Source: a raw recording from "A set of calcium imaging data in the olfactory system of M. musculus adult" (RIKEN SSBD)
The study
In vivo two-photon GCaMP imaging of the adult mouse olfactory system (sensory neuron cell bodies, their axon terminals in glomeruli, mitral/tufted cell dendrites and cell bodies), comparing activity during nasal airflow and during odors at several dilutions. Narrow strips were scanned at about 28 Hz to follow single sniff cycles.

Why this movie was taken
It is one recording of that collection, not chosen for what it shows. A living, tracheotomized mouse expresses GCaMP3 (brighter when calcium rises) in olfactory bulb mitral/tufted cells; that these are dendrites in glomeruli is inferred. Artificial sniffing, one cycle per 0.6 s (inferred). Odor: acetophenone 1:100 (inferred from the file label), for 12 s; stimulus times are not recorded, and onset near 55 s is inferred from other sampled trials of the series. Both panels show the same 282 x 24 µm strip, 0.66 µm per pixel. Top: fluorescence in gray. Bottom: blurred dF/F against the 48-53 s mean (black no change, red to yellow to white increase, blue to cyan decrease). 292 frames, 0.096 s apart, each the mean of 3 scans, cover 48.0-75.9 s of an 81 s recording. No motion or bleaching correction, so shifts can mimic signal.

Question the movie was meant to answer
Does calcium in this strip change with the sniff cycle or around the odor period and, if so, when, where and in which direction?

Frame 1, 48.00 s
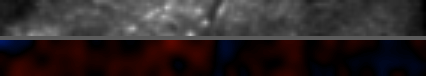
Mitral and tufted cells, the output neurons of the olfactory bulb, each send an apical dendrite into one glomerulus, where it branches into a tuft. There, axons of sensory neurons that share one odorant receptor release glutamate onto it, while local interneurons restrain both the axons and the tuft. Calcium entering during synaptic excitation and spiking brightens GCaMP3. Because the trachea is cannulated, the pump rather than breathing draws air through the nose, about every 0.6 s. In other work airflow alone can drive sensory neurons, partly through their mechanosensitivity, so these cells may follow the sniff before any odor. Acetophenone, expected near 55 s, tests whether this strip is excited, suppressed or left unchanged.

The cells are now in their pre-odor state. Baseline GCaMP3 outlines a textured neuropil with small bright spots, probably dendritic branches packed in glomeruli, and a narrow dark gap that is probably a blood vessel or a border between glomeruli. Calcium is close to its 48–53 s average: slightly above it across the spot-rich neuropil and part of the tissue beyond the gap, slightly below it farther along. So weak a pattern could be one phase of the sniff cycle, but noise or a small tissue shift, especially along the gap, would look similar; one frame cannot tell.

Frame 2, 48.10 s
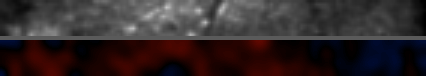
The dendrites remain in their pre-odor state, with no large calcium event over this tenth of a second, about one sixth of a sniff cycle. The broad pattern persists: GCaMP3 stays slightly above its average in the spot-rich neuropil and the tissue just past the dark gap, and slightly below it toward the far end. That persistence makes pure frame-to-frame noise a less likely explanation for the large-scale difference, though a slow drift in tissue position or baseline could also produce it.

The whole tissue just beyond the gap brightens by a few percent, while the spot-rich side hardly changes. Tufts there could be gaining calcium as air is drawn in, slightly later than those on the other side. The step is small, however, and next to such a sharp edge a tiny tissue shift could add to it. GCaMP3 rises and decays slowly relative to this interval, so a sniff-driven response should build over several frames and recur about every six.

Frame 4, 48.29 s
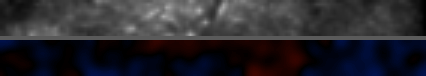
GCaMP3 falls slightly across much of the strip, leaving the dendrites at or just below their pre-odor average. Most of the drop comes in the last tenth of a second: the far-side neuropil and much of the spot-rich neuropil lose their small excess, while the far end stays slightly low. The bright dendritic spots keep their positions, so no large sideways shift explains it.

One possibility is that calcium is being cleared between sniffs as airflow-driven excitation wanes. But GCaMP3 usually takes a few hundred milliseconds to dim, so a widespread drop this quick may instead reflect a small change in focus or detected light. Tissue beyond the dark gap stays weakly above average, though its strongest patches shift, so dendrites there might hold calcium longer, but this is not a clear local response. The earlier broad excess was therefore not a stable regional difference, and a sniff rhythm remains unproven until the fall and recovery repeat.

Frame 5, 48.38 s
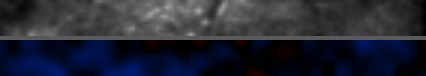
The dendrites lose a little more GCaMP3 signal, and most of the strip now sits slightly below its pre-odor average. The decline is staggered. It deepens in the spot-rich neuropil, most at the end away from the gap, while the tissue just beyond the gap has only come down to about its average. The far neuropil stays slightly low. Tissue beyond the gap also rose last, so its later fall fits a delay of about a tenth of a second better than calcium being held longer there.

Because the fall continues over successive frames, a single noisy frame is a less likely cause. It could be the trough of a sniff cycle: as airflow-driven glutamate release wanes, pumps and exchangers would clear calcium from the tufts, perhaps helped by local inhibition. The bright spots and gap keep their positions, arguing against a large sideways shift, and a focus change would be expected to dim both sides together rather than in sequence, though it could still add to the fall. If the sniff is responsible, the signal should recover within the next few frames and fall again about 0.6 s after this decline.

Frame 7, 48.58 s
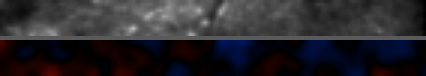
The tuft dendrites may be starting a new sniff-driven calcium rise, since the recovery I predicted has begun, mainly on the spot-rich side of the gap. GCaMP3 first sinks below its pre-odor average across nearly the whole strip at about 48.5 s. Within the next tenth of a second much of the spot-rich neuropil returns to or just above average, most clearly away from the gap. The tissue just beyond the gap stays low, and the neuropil farther along recovers only in patches.

The weak excess returns about 0.5–0.6 s after the one at the start, close to one pump cycle. Renewed airflow could be restoring glutamate release onto some tufts before others, or more strongly. However, small bright spots beside the gap fade at the low point and then reappear in place, as a brief focus shift from heartbeat or breathing would produce. One fall and recovery this small cannot establish a sniff rhythm.

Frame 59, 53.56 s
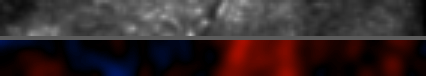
The dendrites have been following a small repeating rhythm, and those just beyond the dark gap now show its largest crest so far, probably because airflow drives an unusually strong burst of excitation in one glomerulus. Since 48.6 s, GCaMP3 on both sides of the gap has risen and fallen by several percent every 0.6 s, one pump cycle, with the band beyond the gap cresting about a tenth of a second after the far end of the spot-rich side. The tissue beyond the band barely takes part. In other work, olfactory bulb output neurons follow airflow in this way without odor [PMC7378796].

The present cycle keeps that order. Both sides are low at 53.27 s; the far end of the spot-rich side crests at 53.46 s, then fades while the band climbs to about 14% above average at 53.56–53.66 s, compared with about 10% at its previous best near 51.84 s. The responding band, roughly 50 µm wide, starts at the gap and ends fairly abruptly, as expected if tufts sharing one receptor's input are activated together.

The tissue also moves by a fraction of a micrometre at nearly the same rate, so motion could add to the rhythm, especially on the spot-rich side. The band's delay and its one-sided size are harder to explain that way. The crest comes about 1.5 s before the inferred odor onset, so a strong airflow-driven or spontaneous burst is likelier than early odor.

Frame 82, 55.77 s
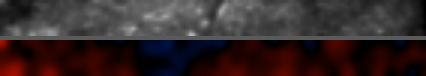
The large crest ended within one pump cycle, and the dendrites have returned to their small airflow rhythm. GCaMP3 in the band falls back to its average by 53.94 s, only about 0.3 s after the crest, so the tufts received one brief burst rather than sustained drive. Smaller band crests follow at 54.23, 54.90 and 55.38 s, each about a tenth of a second after a crest at the far end of the spot-rich side, with lows near 53.9, 54.6, 55.1 and 55.7 s. The 53.56 s event therefore looks like one strong beat of this repeating input, not the arrival of odor, which should have kept driving these tufts.

The newest cycle begins as usual: both sides are low at about 55.67 s, and by 55.77 s the far end and the band have risen slightly, while neuropil near the gap stays low. Small bright spots fade and return with some cycles, so focus may contribute.

If odor began near 55 s, it has produced no clear excitation or suppression here yet; odor delivery and sensory transduction could still delay a response.

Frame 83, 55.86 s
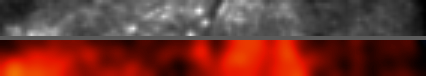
The dendrites just beyond the dark gap receive a new and much stronger burst of excitation, and tufts at the far end of the spot-rich side join them. Both regions were slightly above average at 55.77 s; within a tenth of a second GCaMP3 climbs to about 30% above it, twice the largest airflow crest. The band beyond the gap again ends fairly abruptly after 50–60 µm, matching the 53.56 s burst, so it is probably the same glomerulus. The tissue between the two regions gains about half as much and the far neuropil least, as expected if glomeruli differ in receptor input.

Timing and size now fit the first odor-driven sniff: the rise starts on the regular cycle but outgrows it at once. Spots beside the gap also sharpen, so a focus change may add to the signal. Sustained or repeated rises would favor acetophenone.

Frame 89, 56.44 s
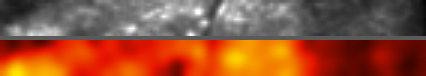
The tufts now show repeated excitation with incomplete recovery, the pattern expected if odor-driven glutamate release returns with each sniff. After the 55.86 s rise, GCaMP3 peaks near 56.05 s on the spot-rich side and at about 56.05–56.15 s in the band beyond the gap. Both then decline partway, and a second rise begins by 56.44 s, about 0.6 s after the first and so one pump cycle later.

The band stays well above average through the trough, whereas the spot-rich side loses more of its gain. Calcium or slow GCaMP3 unbinding probably carries over between sniffs, and the band's input may last longer. The far end of the spot-rich side reaches its highest level yet on the second rise, while neuropil beyond the band remains only weakly elevated.

Tissue between the two strong regions joined by 55.96 s, so its small gain in my last note was partly a delay. Acetophenone is now the likelier driver, although focus changes may add to the fast, shared swings.

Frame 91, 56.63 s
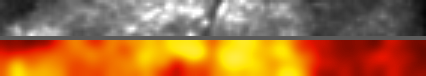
The second sniff's excitation continues to build, and calcium now climbs in the tufts on both sides of the gap. Most of the gain comes in the first tenth of a second, as expected when a new round of glutamate release adds to calcium left from the previous sniff. GCaMP3 then rises more slowly in the band and in the neuropil facing it across the gap, where clustered bright branches intensify in place.

The far end of the spot-rich side behaves differently: it levels off and dims slightly by 56.63 s while the neuropil near the gap is still brightening. Such different time courses suggest separate groups of tufts with different input timing or local inhibition, and are hard to explain by focus alone. The neuropil facing the band now reaches about 64% above average and the band about 77%, whereas at 53.56 s only the band rose strongly, so they are probably different glomeruli.

Beyond the band's sharp edge, neuropil rises less, to about 23–29%, from weaker input or perhaps scattered out-of-focus light.

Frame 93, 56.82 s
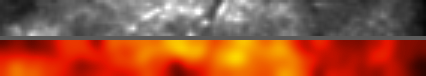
The tufts pass the crest of the second sniff's response, and calcium begins to fall on both sides of the gap, probably because glutamate release wanes and pumps and exchangers remove calcium faster than it enters. The decline starts gently and unevenly: by 56.72 s the spot-rich side has dimmed, especially away from the gap, while the band keeps most of its signal. In the next tenth of a second both drop more steeply, yet both stay well above the pre-odor average, so calcium or slow GCaMP3 unbinding again carries over. Local inhibition could hasten the fall, but these frames cannot show it.

The weakly active neuropil beyond the band does not fall with it, and one patch there even gains slightly. That argues against uniform dimming, and makes scattered light from the band a poorer explanation than I suggested. Its input may be weaker and later, though the gain is near flicker size. If the pump sets the rhythm, a third rise should begin near 57.0 s.

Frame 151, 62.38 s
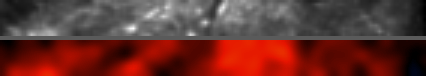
The odor response has passed its peak and weakened throughout the strip, but persists most in the band beyond the gap. The third rise begins near 57.0 s as predicted and crests at 57.20 s, the strongest moment so far: about 86% above average in the band, 50–65% on the spot-rich side and 33–38% beyond the band. Crests then recur every 0.6 s but shrink. The band still reaches about half its peak at 62.00 s, whereas the spot-rich side keeps only about a third.

Uniform bleaching would not affect the two sides differently, and spots keep their places, so the tufts have probably adapted to different degrees. Sensory-neuron adaptation or local inhibition could cause this; in other work, prolonged odor leaves sensory input to glomeruli reduced [PMC4585128].

In the latest cycle, calcium in the band climbs quickly from 61.81 s, crests at 62.00–62.09 s, then sinks without returning to average by 62.29 s. The spot-rich side swings more weakly and nearly reaches average. During the odor, neuropil beside the gap also crests about 0.05–0.07 s after the far end, whereas before odor they crested nearly together. Odor-driven input may reach those tufts later in the cycle than airflow-driven input, though light from the band could add to the delay. The sustained, sniff-timed input strengthens the case for acetophenone as the driver.

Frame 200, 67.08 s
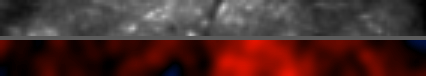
The tufts beyond the gap are still excited sniff by sniff near the expected end of the 12 s odor, so their input has weakened but not adapted away. Their crests continue every 0.6 s, sinking from about 47% above average at 62.57 s to about 31% at 64.97 s, then returning to about 45% from 65.64 s. That recovery argues against a simple run-down of the input; its cause is not shown. In the latest cycle GCaMP3 climbs from a weak excess at 66.50 s to a crest at 66.79–66.89 s, about eight cycles after the 62.00–62.09 s crest, then falls as glutamate release probably wanes and calcium is cleared. This strong swing in one glomerulus-sized band fits pump-timed release better than a focus change shared by the whole strip.

The spot-rich side now nearly returns to its pre-odor average between sniffs. Its far end still joins in, but more weakly, cresting at 66.70 s and largely fading by 66.98 s, ahead of the band. Earlier input or stronger local inhibition could cause this; these frames cannot separate them.

The band remains above average at 67.08 s. This decline could be ordinary recovery or odor ending; the next few sniffs should distinguish them.

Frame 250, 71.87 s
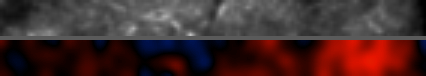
The band loses its sustained odor drive about 12 s after it began, while the neuropil beyond it becomes the most active tissue. The band still crests at about 46% above average at 67.46 s, but only 30% at 68.04 s and 14% at 68.61 s, as expected if acetophenone is leaving the nose and its sensory axons release less glutamate. It then stays near its pre-odor average and dips just below it from 70.6 to 71.3 s, no deeper than its lows before odor. That supports odor as the source of the plateau.

A sniff-timed swing remains. In the latest cycle GCaMP3 rises from 71.30 s, cresting first at the far end of the spot-rich side (71.49–71.59 s), then in the band (71.68 s), the same order as before odor. Tissue movement has slid out of step with this rhythm since the start, so it cannot be the main source, though focus may add to it.

The neuropil beyond the band rises from about 8% at 67.08 s to 30% at 68.04 s, then stays elevated with weak sniff modulation. The same rise follows odor in three repeat trials of this strip, each starting from a similar low baseline, so random drift is an unlikely cause. These tufts may be released from odor-evoked inhibition or rebound; in other work, some neurons around glomeruli are excited when odor ends [PMC3578271]. The tissue shifts by about 0.6 µm at this stage, far too little sideways to explain the gain, but a repeatable change in depth could contribute.

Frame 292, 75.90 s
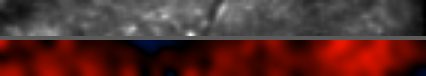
The tufts have settled into a post-odor state in which sniff-timed swings continue but the band beyond the gap is no longer held active. GCaMP3 in the band sinks below its pre-odor average by 75.42–75.52 s, seven pump cycles after the 71.30 s low, then recovers only to a modest excess. Losing the plateau but keeping the rhythm fits odor-driven glutamate release ending while airflow, or perhaps residual odor, still excites the tufts.

The far end of the spot-rich side again leads: it rises from 75.61 s, crests at 75.80 s and dims while the band is still climbing. That repeated order favors different input timing, although the crest sits at the strip's edge, so tissue motion may add to it.

Neuropil beyond the band stays well above its pre-odor average throughout. Its calcium waxes and wanes slowly, from about 35% at 72.54 s to 19% at 73.79 s and 33% at 74.65 s, with little sniff modulation, so its drive is probably less tied to airflow than the band's. The elevation also lasts this long in repeat trials, which favors a prolonged response to odor ending over random drift; a repeatable change in focus is not excluded.

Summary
Odorant-sensitive axons excite mitral/tufted dendrites glomerulus by glomerulus, and the pumped sniff divides this input into pulses that GCaMP3 partly smooths. Before odor (48–55.7 s), calcium already swings by several percent every 0.6 s on both sides of the dark gap, with the band beyond the gap cresting about 0.1 s after the far end of the spot-rich side. The 53.56 s rise is the largest of these crests in the band, after a smaller one near 51.8 s.

From 55.86 s, dendrites on both sides of the gap gain calcium strongly. Rises at 0.6 s intervals build on incomplete recovery and peak on the third sniff, at 57.20 s: about 86% above average in the band, 50–65% on the spot-rich side and 33–38% beyond the band. Excitation then weakens, probably through adaptation or local inhibition, more on the spot-rich side than in the band. The band's crests sink to about 31% near 65 s, then return to about 45%. Its plateau ends between 67.5 and 68.6 s, about 12 s after it began. Neuropil beyond the band then rises to about 30% and stays elevated through 75.90 s, while small sniff-timed swings continue elsewhere.

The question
Answered yes for both parts, with limits. Around the odor period calcium increases, most strongly and persistently in the band beyond the gap, from 55.86 s to about 68 s. Three repeat trials of the strip rise at 55.5–55.7 s and fall near 67–69 s, supporting acetophenone as the driver although stimulus times are unrecorded. Calcium also changes with the sniff: a rhythm at 1.65–1.68 cycles per second is present before, during and after odor. The swing roughly doubles in the band during odor. The tissue moves by a fraction of a micrometre at nearly the same rate, but that movement slides out of step while the band's delay stays near 0.07–0.12 s, so motion can add to the rhythm but does not explain it. No sustained suppression is evident during odor.

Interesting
1. The two sides of the gap start together but weaken differently: by 62.00 s the band keeps about half its peak and the spot-rich side about a third. They may be different glomeruli with different receptor affinity, adaptation or inhibition. I am confident of the difference, not its cause. Repeat at several dilutions while imaging sensory axons and dendrites together.

2. Sniff timing differs between regions and changes with odor. The band trails the far end by about 0.07–0.12 s throughout, in all four trials. Neuropil beside the gap crests nearly together with the far end before odor but 0.03–0.07 s later during most of the odor. Odor-driven input may arrive later in the cycle than airflow-driven input, though light from the band could mimic part of this. Confidence is fairly high for the lags, low for the cause. Vary odor dilution and pump timing with motion correction.

3. As the band's plateau ends, neuropil beyond it rises and stays high for at least 8 s, and the same happens in three repeat trials from a similar starting baseline. This fits an off response, by release from inhibition or rebound in a separate glomerulus. Confidence is moderate: random drift is unlikely, but a repeatable focus change is possible. Repeat with blank trials, a calcium-insensitive reference label and local blockade of inhibition. The band's dip at 70.6–71.3 s is no deeper than its pre-odor lows, so it is not evidence of after-inhibition.

